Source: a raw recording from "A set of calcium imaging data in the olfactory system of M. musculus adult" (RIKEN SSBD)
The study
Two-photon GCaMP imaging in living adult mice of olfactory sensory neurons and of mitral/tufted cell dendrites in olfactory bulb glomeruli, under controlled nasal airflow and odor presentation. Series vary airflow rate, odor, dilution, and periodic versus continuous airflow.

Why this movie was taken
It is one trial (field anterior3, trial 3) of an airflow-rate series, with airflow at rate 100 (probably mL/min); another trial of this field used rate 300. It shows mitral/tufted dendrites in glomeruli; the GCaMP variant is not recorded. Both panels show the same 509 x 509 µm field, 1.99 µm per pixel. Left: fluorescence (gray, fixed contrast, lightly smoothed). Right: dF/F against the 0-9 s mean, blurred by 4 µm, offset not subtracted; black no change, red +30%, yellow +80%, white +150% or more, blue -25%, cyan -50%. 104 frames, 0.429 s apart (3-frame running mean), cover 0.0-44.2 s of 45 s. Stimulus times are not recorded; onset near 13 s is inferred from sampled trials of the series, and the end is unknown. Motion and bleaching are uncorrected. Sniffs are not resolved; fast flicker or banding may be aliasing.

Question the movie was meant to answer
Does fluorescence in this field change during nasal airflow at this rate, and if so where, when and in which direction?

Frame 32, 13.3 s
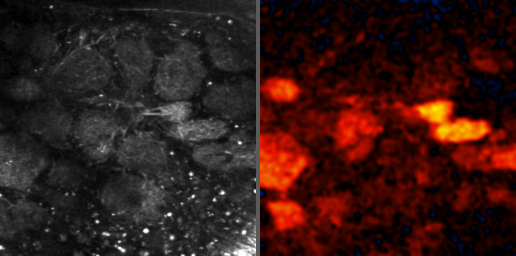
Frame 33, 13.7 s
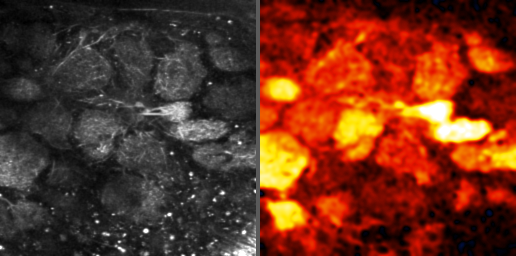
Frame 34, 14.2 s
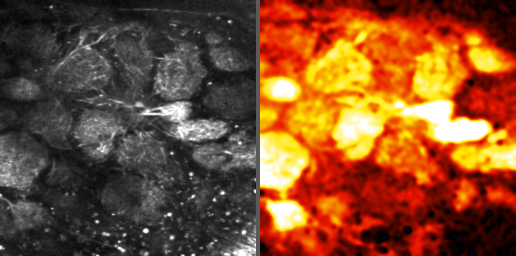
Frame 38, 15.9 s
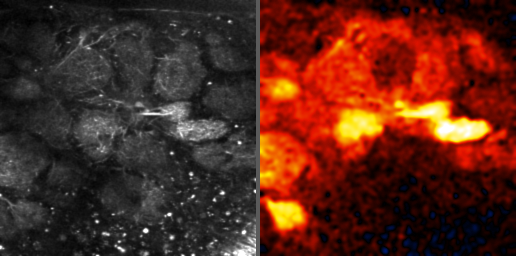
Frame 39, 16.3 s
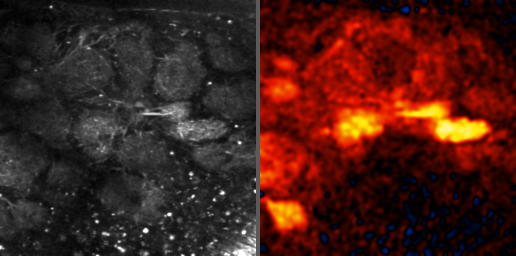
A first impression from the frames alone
The late rises fall in glomeruli that responded weakly or briefly at onset. The notes describe the 24-30 s rises one by one as unsynchronized. Put together, the four clearest risers at 26-30 s are glomeruli that stayed comparatively low at 14-15 s or lost their response first; the one between bundle and round glomerulus was already a dark gap at 15.9 s. The tuft-bearing strong responder sits below baseline at the same time, and the strong pair is at rest. The late pattern therefore looks partly like a negative of the onset pattern. Release from lateral inhibition after the strong glomeruli fall silent is one possible cause; independent spontaneous input is another. The rises are only about 4-10% and the set is small.

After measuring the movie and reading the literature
One weak glomerulus brightens after nasal airflow ends
After air stopped flowing through a mouse's nose, one of 19 smell-processing clusters, one that had barely responded to the air, became 15-18% brighter for about 10 seconds in both of two trials, but the idea that weak clusters in general brighten afterwards failed in the second trial.

Air flowing through the mouse's nose lit up nearly every glomerulus in this field from about 13 s. The first reader saw small later rises and proposed that they fall in weak onset responders, perhaps released from inhibition by strong neighbours. The test that rule most needed, repetition in the rate-300 trial of the same field, came out against it. Tests of the mechanism could not be run: no manipulation of inhibition, breathing trace or stimulus times exist.

In the rate-100 trial the rises are real: 4 of the 5 weakest responders rose, against 2 of the other 14. Peak and late level correlate at rho -0.44 to -0.49 over 19 ROIs, borderline, and at -0.74 only after dropping three poor regions post hoc. The weakest ROI did not rise. The claim that risers lost their response first has the wrong sign (+0.28).

In rate 300, onset strength keeps its ranking (rho 0.98), yet only 2 of the 5 weakest rose, one by 2.5%. The correlation is -0.22 to -0.27, not significant, and -0.02 by tiles. Correlations of similar size but opposite sign occur before airflow, so such values in a small set deserve caution.

One of 19 ROIs rose clearly in both trials: the small glomerulus beside the large edge one. It dipped to 3-4% as other signals fell near 23 s, averaged 17% at 25-31 s, and returned to -1% and 4% by 39-44 s. The change fills it and ends about 50 µm from its centre. The tuft-bearing neighbour fell below rest in both trials, although in rate 100 activity early in the baseline accounts for part of that.

Could processing or movement have made this? The 3-frame averaging is too short. Fine structure did change after airflow (local correlation 0.99 to about 0.96), and nearby puncta dimmed by 4-7%, but the structural change persists when the rise has gone. Drift is at most 0.3 px. Focus is therefore unlikely, not excluded.

What is seen is a repeatable late rise in one glomerulus. That airflow offset triggers it is inferred; release from inhibition is untested and has evidence against it, since this glomerulus was above baseline late in airflow and its peak is slow for rebound. Changed breathing remains open. OFF responses and rebound firing after odor are known in the glomerular layer (PMC3578271). The probable source paper, Iwata et al. 2017, could not be opened, so whether it plots this is unknown. Repeated trials with airflow and breathing traces would decide.

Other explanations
1. Release from lateral inhibition (first reader). For: rises follow the silencing of strong glomeruli; the glomerulus below the strands was at -0.03 to -0.07 at 19-24 s in rate 100, then reached +0.11. Against: the small glomerulus was above baseline late in airflow (+0.10, +0.12), though neighbour light could hide suppression; the below-strands glomerulus was at +0.11 to +0.15 late in rate-300 airflow; stronger rate-300 drive gave smaller rises in three of four; peaks come 4-7 s after offset, slow for rebound. Not manipulated. About 15-20%.

2. Independent spontaneous or breathing-linked input. For: edge and top-left traces do not repeat (correlation 0.01, -0.13). Against: the small glomerulus repeats. About 50% for the smaller rises, 15-20% for the small glomerulus; two trials cannot exclude coincidence.

3. Baseline artefact for the undershoot. For: the tuft-bearing glomerulus was active at 0-2 s in rate 100, inflating F0. Against: -0.15 in rate 300 lies far below its pre-airflow range of -0.03 to +0.03. Likely for much of the rate-100 dip.

4. Drift, focus or blood-volume change. For: local structural correlation falls from 0.99 before airflow to 0.97 and 0.96 after; bright puncta near the small glomerulus fall 4% and 7%; sharpness there falls slightly in rate 300 (0.0212 to 0.0201). Against: those structural changes are the same at 39-44 s, when the rise has gone; in-plane drift is at most 0.3 px; registration changes nothing. About 10%.

5. Changed breathing after offset. Not recorded. Known to produce apparent offset responses in awake mice (PMC3610170). Cannot be excluded and overlaps the best reading.

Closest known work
Nearest, passages opened: PMC3578271. OFF responses to odor end in juxtaglomerular neurons, 2% of responding glomerular regions with OFF responses, rebound above the pre-stimulus rate in 4 of 7 odor-inhibited neurons. Same: glomerular-layer activity after stimulus end, in a small minority. Differs: odor, mostly juxtaglomerular cells. What is left as new: an offset-related rise in mitral/tufted dendrites after odor-free airflow, in 1 of 19 ROIs of one field.
PMC3610170 (passages opened): mitral/tufted calcium imaging; offset responses can arise from sniff bursts. Differs: odor, sniffs recorded.
PMC8059884 (passages opened): calcium suppression in mitral/tufted cells nearly always accompanies reduced glutamate input, little evidence for lateral inhibition. Odor, not airflow.
PMC8127944 (passages opened): Methods cite rebound excitation of tufted cells and include 1 s after the plume; much shorter time scale.
PMC13116878 (passages opened): basal glomerular activity depends on nasal airflow; no offset effect in passages read.
PMC3027679 (passages opened): flow rate alters rat bulb activity; no post-airflow map in passages read.
PMC11908152 (passages opened): interglomerular inhibition shapes odor responses; no offset rebound in passages read.
PMC6367436 and PMC4801895 (opened): searched for rebound, no match.

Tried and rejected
- Decay as predictor of the late rise: wrong sign in rate 100.
- Drift, background offset, resting brightness as causes of the rate-100 correlation: it survived registration, subtraction and partial rank correlation.
- Single-glomerulus leverage: dropping the small and tuft-bearing glomeruli leaves rho -0.70 in rate 100 (16-ROI set) but -0.27 in rate 300.
- Pre-airflow windows (9-12.5 s): opposite sign, +0.22 and +0.40 for peak; other predictors reach +0.5 there with p about 0.03, so small-sample correlations of this size also arise before airflow.
- Later windows: rate 300 (16 ROIs) reaches rho about -0.6 after 29 s and still at 44 s; not specific to the claimed time.
- Focus test: structural change persists when the rise has gone.
- Processing: the 3-frame running mean spreads 1.3 s and cannot make a 10-s rise, but can blur the offset. Four identical frames (56-59) in the rate-300 file hide about 1.3 s right after offset. Display contrast clips about 0.1% of pixels, and 8-bit gray is quantised. The 0-9 s baseline can create undershoots.
- Limits: hand-drawn ellipses, post hoc 16-ROI set, several windows tested without correction, ROIs not independent, one field.

